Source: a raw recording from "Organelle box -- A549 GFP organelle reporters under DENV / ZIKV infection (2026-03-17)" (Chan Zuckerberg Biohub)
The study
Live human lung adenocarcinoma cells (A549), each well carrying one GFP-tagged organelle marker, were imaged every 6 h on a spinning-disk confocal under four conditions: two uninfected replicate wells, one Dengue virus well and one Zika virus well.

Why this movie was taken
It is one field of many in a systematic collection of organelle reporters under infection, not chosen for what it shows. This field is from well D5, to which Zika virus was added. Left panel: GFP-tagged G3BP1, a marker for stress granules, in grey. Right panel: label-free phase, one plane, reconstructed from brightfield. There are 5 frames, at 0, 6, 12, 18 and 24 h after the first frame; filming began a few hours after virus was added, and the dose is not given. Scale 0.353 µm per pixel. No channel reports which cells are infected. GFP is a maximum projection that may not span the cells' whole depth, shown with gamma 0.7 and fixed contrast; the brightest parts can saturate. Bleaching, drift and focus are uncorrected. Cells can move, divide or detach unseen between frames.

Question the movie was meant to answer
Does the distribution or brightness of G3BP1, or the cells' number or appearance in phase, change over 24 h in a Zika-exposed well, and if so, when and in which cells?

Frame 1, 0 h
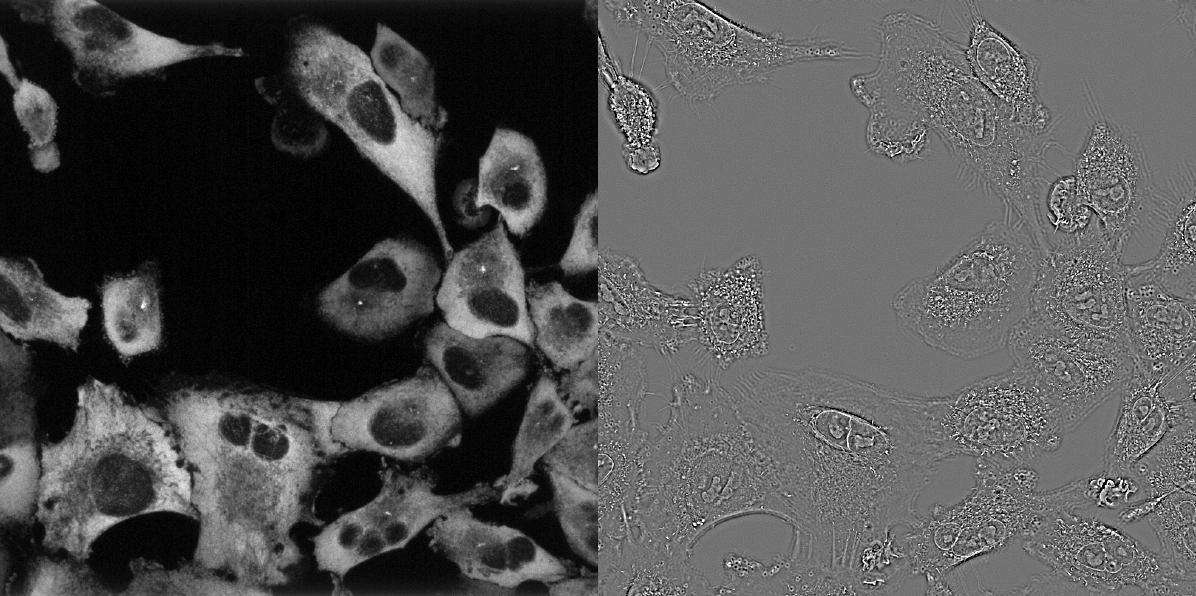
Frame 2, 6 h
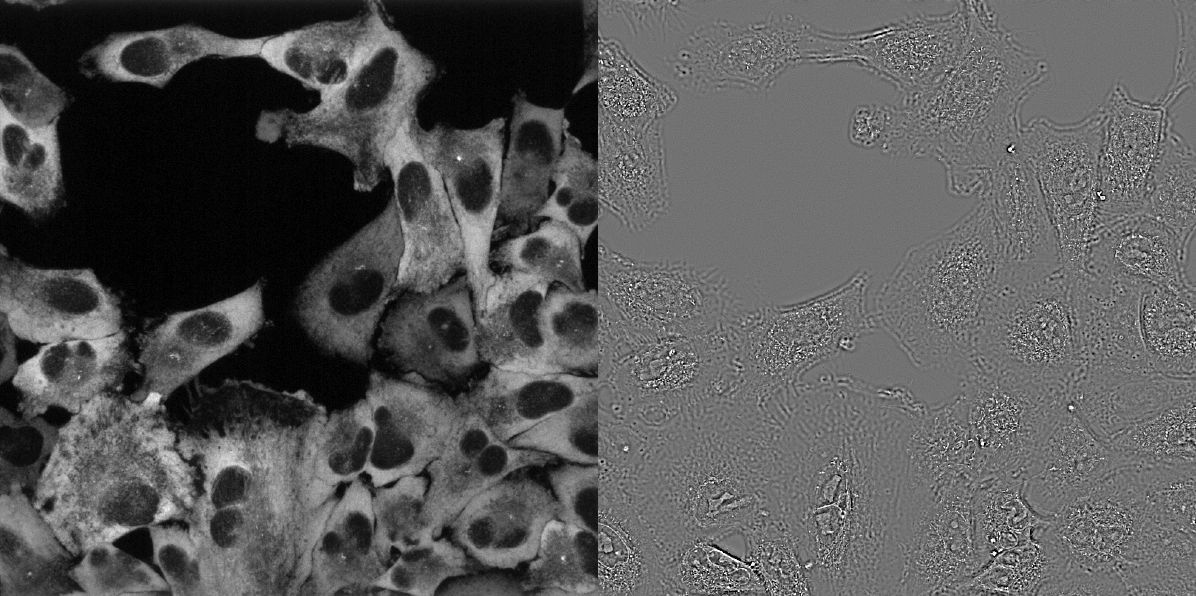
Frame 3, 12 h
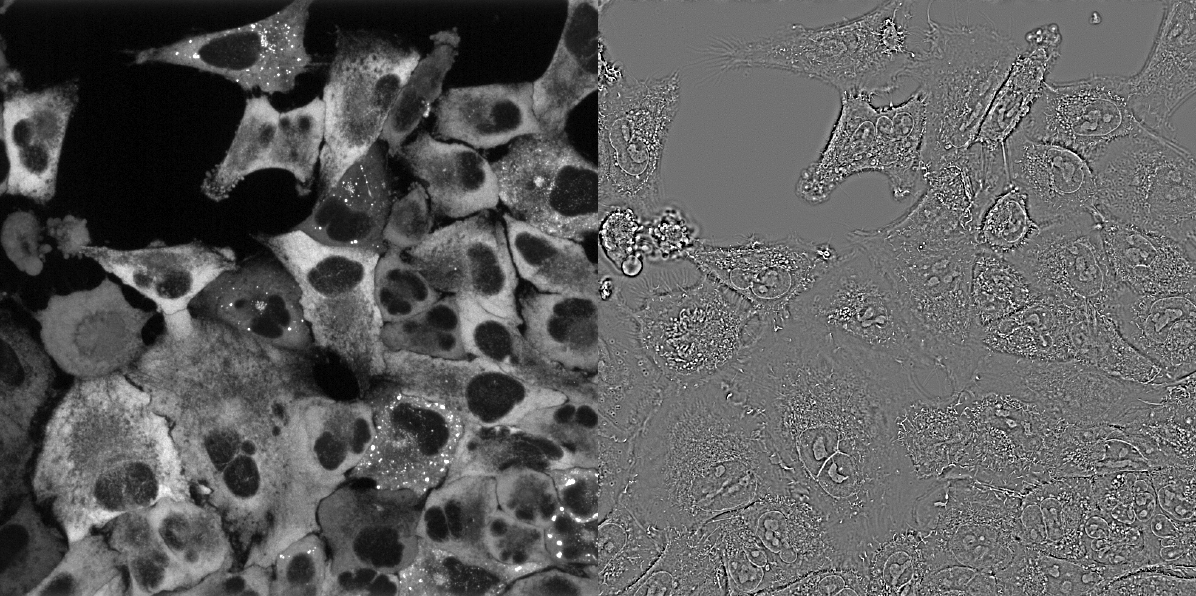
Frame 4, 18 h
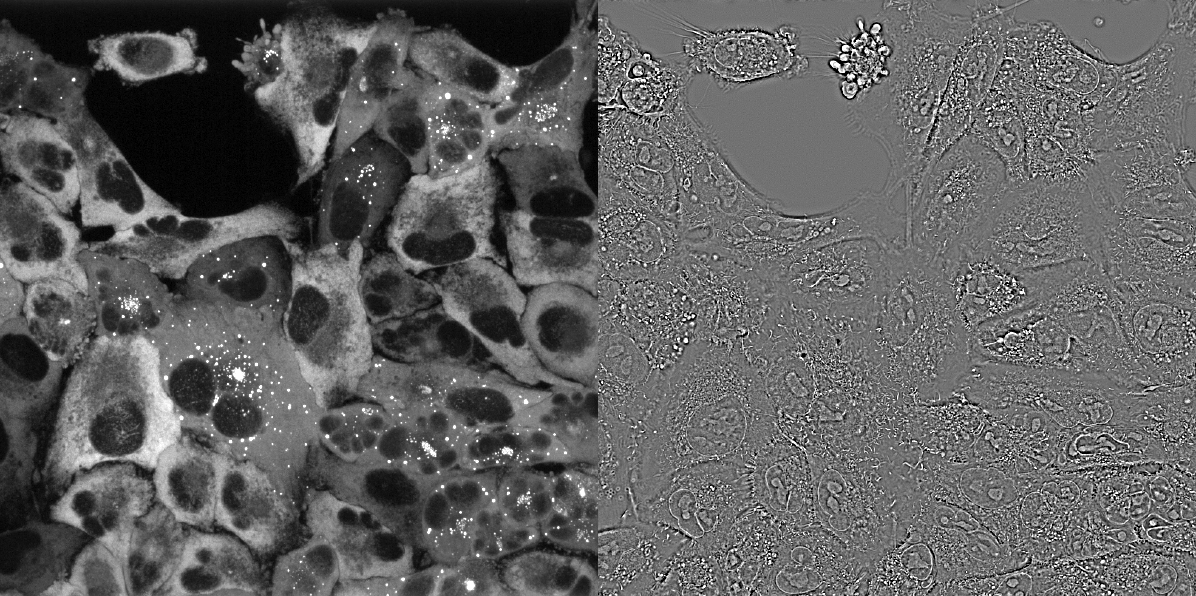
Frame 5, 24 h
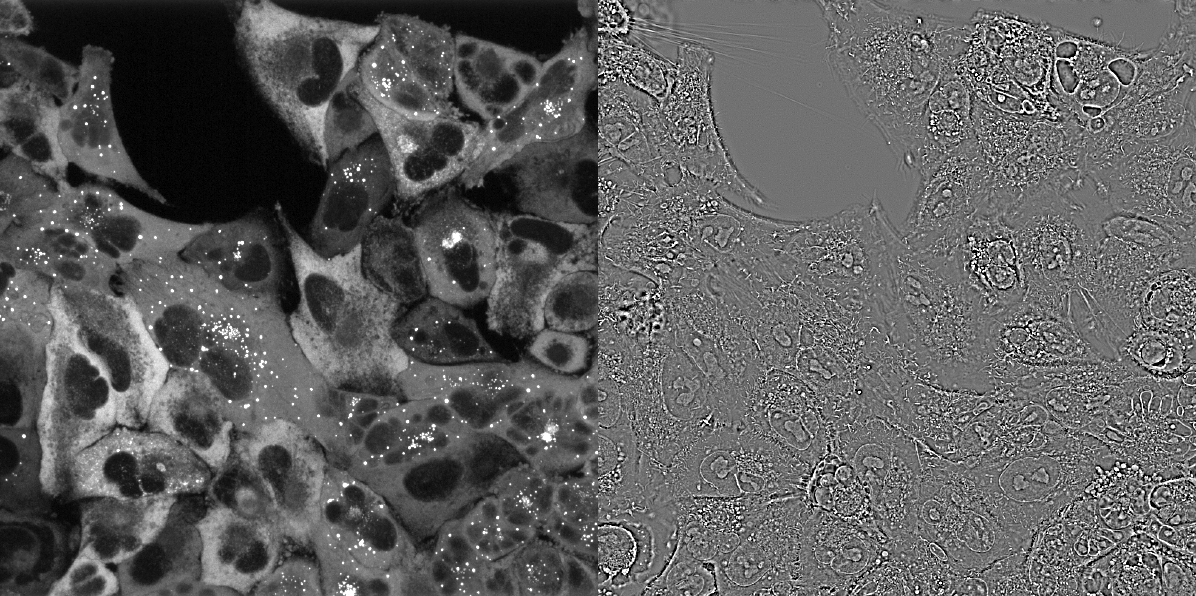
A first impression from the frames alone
Granule assembly coincides with loss of the mottled organelle shadows: the cytosol switches from textured to smooth. Seen: the binucleate cell is mottled and granule-free at 12 h, then smooth and granulated at 18 and 24 h. Other granulated cells are mostly smooth, while granule-free neighbours at the same time and focus stay mottled. Established: organelles exclude cytosolic G3BP1, and flaviviruses remodel ER into compact juxtanuclear factories. Inference: two linked changes may occur, G3BP1 condensation plus a whole-cell rearrangement or collapse of ER, mitochondria or polysome-rich cytoplasm. Polysome loss after RNA decay or translational arrest could itself homogenise the G3BP1 signal. The texture change might therefore report the cell's state independently of granules.

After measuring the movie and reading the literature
One cell's G3BP1 smooths as granules appear
In one large Zika-exposed lung cell followed over time, a stress-granule protein that was blotchy became even between the granules once granules appeared, but a thicker cell could produce the same look and the cause was not tested.

G3BP1 is a cytosolic RNA-binding protein that scaffolds stress granules. The first reader saw its signal turn from mottled to smooth when granules appear in a Zika-exposed well. The tests that would decide the cause (thickness, an inert cytosolic fluor, ER, RNA or RNase L state) cannot be run here, and a blinded count of cells was not made.

The change is clear in one of two cells followed. The large binucleate cell has a punctum-masked texture of 0.084, 0.064 and 0.095 at 0, 6 and 12 h, and 0.040 and 0.029 at 18 and 24 h, with granules (another spot set agrees). Its cytosol does not dim overall, and its regions become equally bright. Two mottled neighbours stay at 0.08-0.12, which argues against bleaching, display scaling or field-wide focus. The second cell, in ZIKV_4, fell with one spot set (0.085 to 0.046) and rose with another containing border spots (0.069 to 0.087).

Patches agree at moderate and high brightness in the main movie (AUC 0.85, 0.93) but not in dim bins (0.51, 0.40), and at 12 h granule-rich patches were rougher. Patches overlap, and granule state is confounded with time. Smooth granulated cells are visible in three of three other infected fields, two from the same well, with AUC 0.58-0.81, and in neither uninfected field. Yet bright granule-free uninfected patches are as smooth (0.050-0.059), and the brightest spots in both followed cells were already smooth before granules. Smoothness is therefore not specific to virus or granules.

The coupling is also not strict: a 12 h cell with irregular granules, a dim granulated cell and the one granulated uninfected cell measured textured, the dim one perhaps for technical reasons.

The maximum projection could have produced the effect: a cell that becomes taller fills in its shadows and levels its brightness. This rival (35%) is nearly as likely as my slight favourite (40%), loss of RNA- or polysome-bound G3BP1. The latter rests on granule form resembling RNase L-dependent bodies (PMC7008361) and on known RNase L effects in A549 (PMC9651596); the expected nuclear shift was inconclusive. Mitochondrial collapse is not supported, as threads remain in phase; ER is untested.

The nearest paper opened, PMC7008361, describes the granules, not, in the passages read, the texture between them; that is all that is left as new. Imaging every 15-30 min with z-stacks, a cytosolic control, an ER marker and RNase L- or PKR-deficient cells would decide.

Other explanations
1) Cell-by-cell thickness or position under the maximum projection (about 35%). For: projection through a taller cell fills shadows and levels brightness, as seen here; the brightest spots were already smooth before granules; bright uninfected patches are as smooth as granulated ones. Against: two neighbours in the same frames remain mottled, which argues against a field-wide focus change but not against a change in this cell. 2) Collapse of ER and mitochondria (about 15%). For: flaviviruses concentrate ER perinuclearly (PMC10754076, abstract only). Against for mitochondria: thread-like structures remain in phase at 18-24 h, and phase SD in the cell does not fall (18-43, 30-42, 22-41), though phase SD also rises in a neighbour, so it is weak evidence. ER is untested. 3) Ordinary depletion of the dilute pool by any granule (about 7%). Against: the binucleate cell's median cytosol does not dim; two granulated cells with irregular granules, one of them uninfected, measure textured. 4) Mismatch of the cell across 6 h, mask or noise artefact (about 3%). Against: two nuclei and position persist and two spot sets agree; identity is by eye.

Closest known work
Nearest: PMC7008361 (opened, passages): in A549/U-2 OS cells RNase L activation by poly(I:C) gives small spherical G3BP1 bodies distinct from stress granules. Same: cell line, marker, granule form. Differs: no flavivirus; the passages read do not describe texture between granules. What is left as new is only the smoothing of the remaining pool, in one clear cell. PMC9651596 (opened, passages): RNase L activation shifts G3BP1 to the nucleus (poly(I:C)) and PABPC1 (dengue) in A549; differs: nuclear ratio, not texture. PMC10312499 (opened, passages): polysome collapse and mRNA condensation increase mesoscale diffusivity (yeast, U2OS); differs: particle tracking, no virus. PMC6613768 (opened, passages): Zika in Huh7 relocates G3BP1 to dsRNA sites; mock is diffuse; differs: fixed cells, no texture. PMC10653888 (opened, passages): Zika and dengue 4 give PKR-dependent p-eIF2alpha in A549 after 12 h, peaking at 24 h; no G3BP1 imaging in the passages. PMC8177694 (opened, passages): dengue mRNA escapes RNase L. PMC10754076 (abstract only): perinuclear ER; no G3BP1.

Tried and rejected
A lenient puncta threshold counted mottle as granules in every movie, replaced in a check. Texture maps are dominated by nuclei and borders; the binucleate cell reads clearly, but smooth areas also appear in uninfected cells. Dim cells could not be measured reliably. Some first spots fell near nuclei or borders and were redrawn on gridded crops. Nuclear:cytoplasmic ratio was inconclusive. Folder other8 could not be viewed and was not used. A blinded per-cell count was not done.

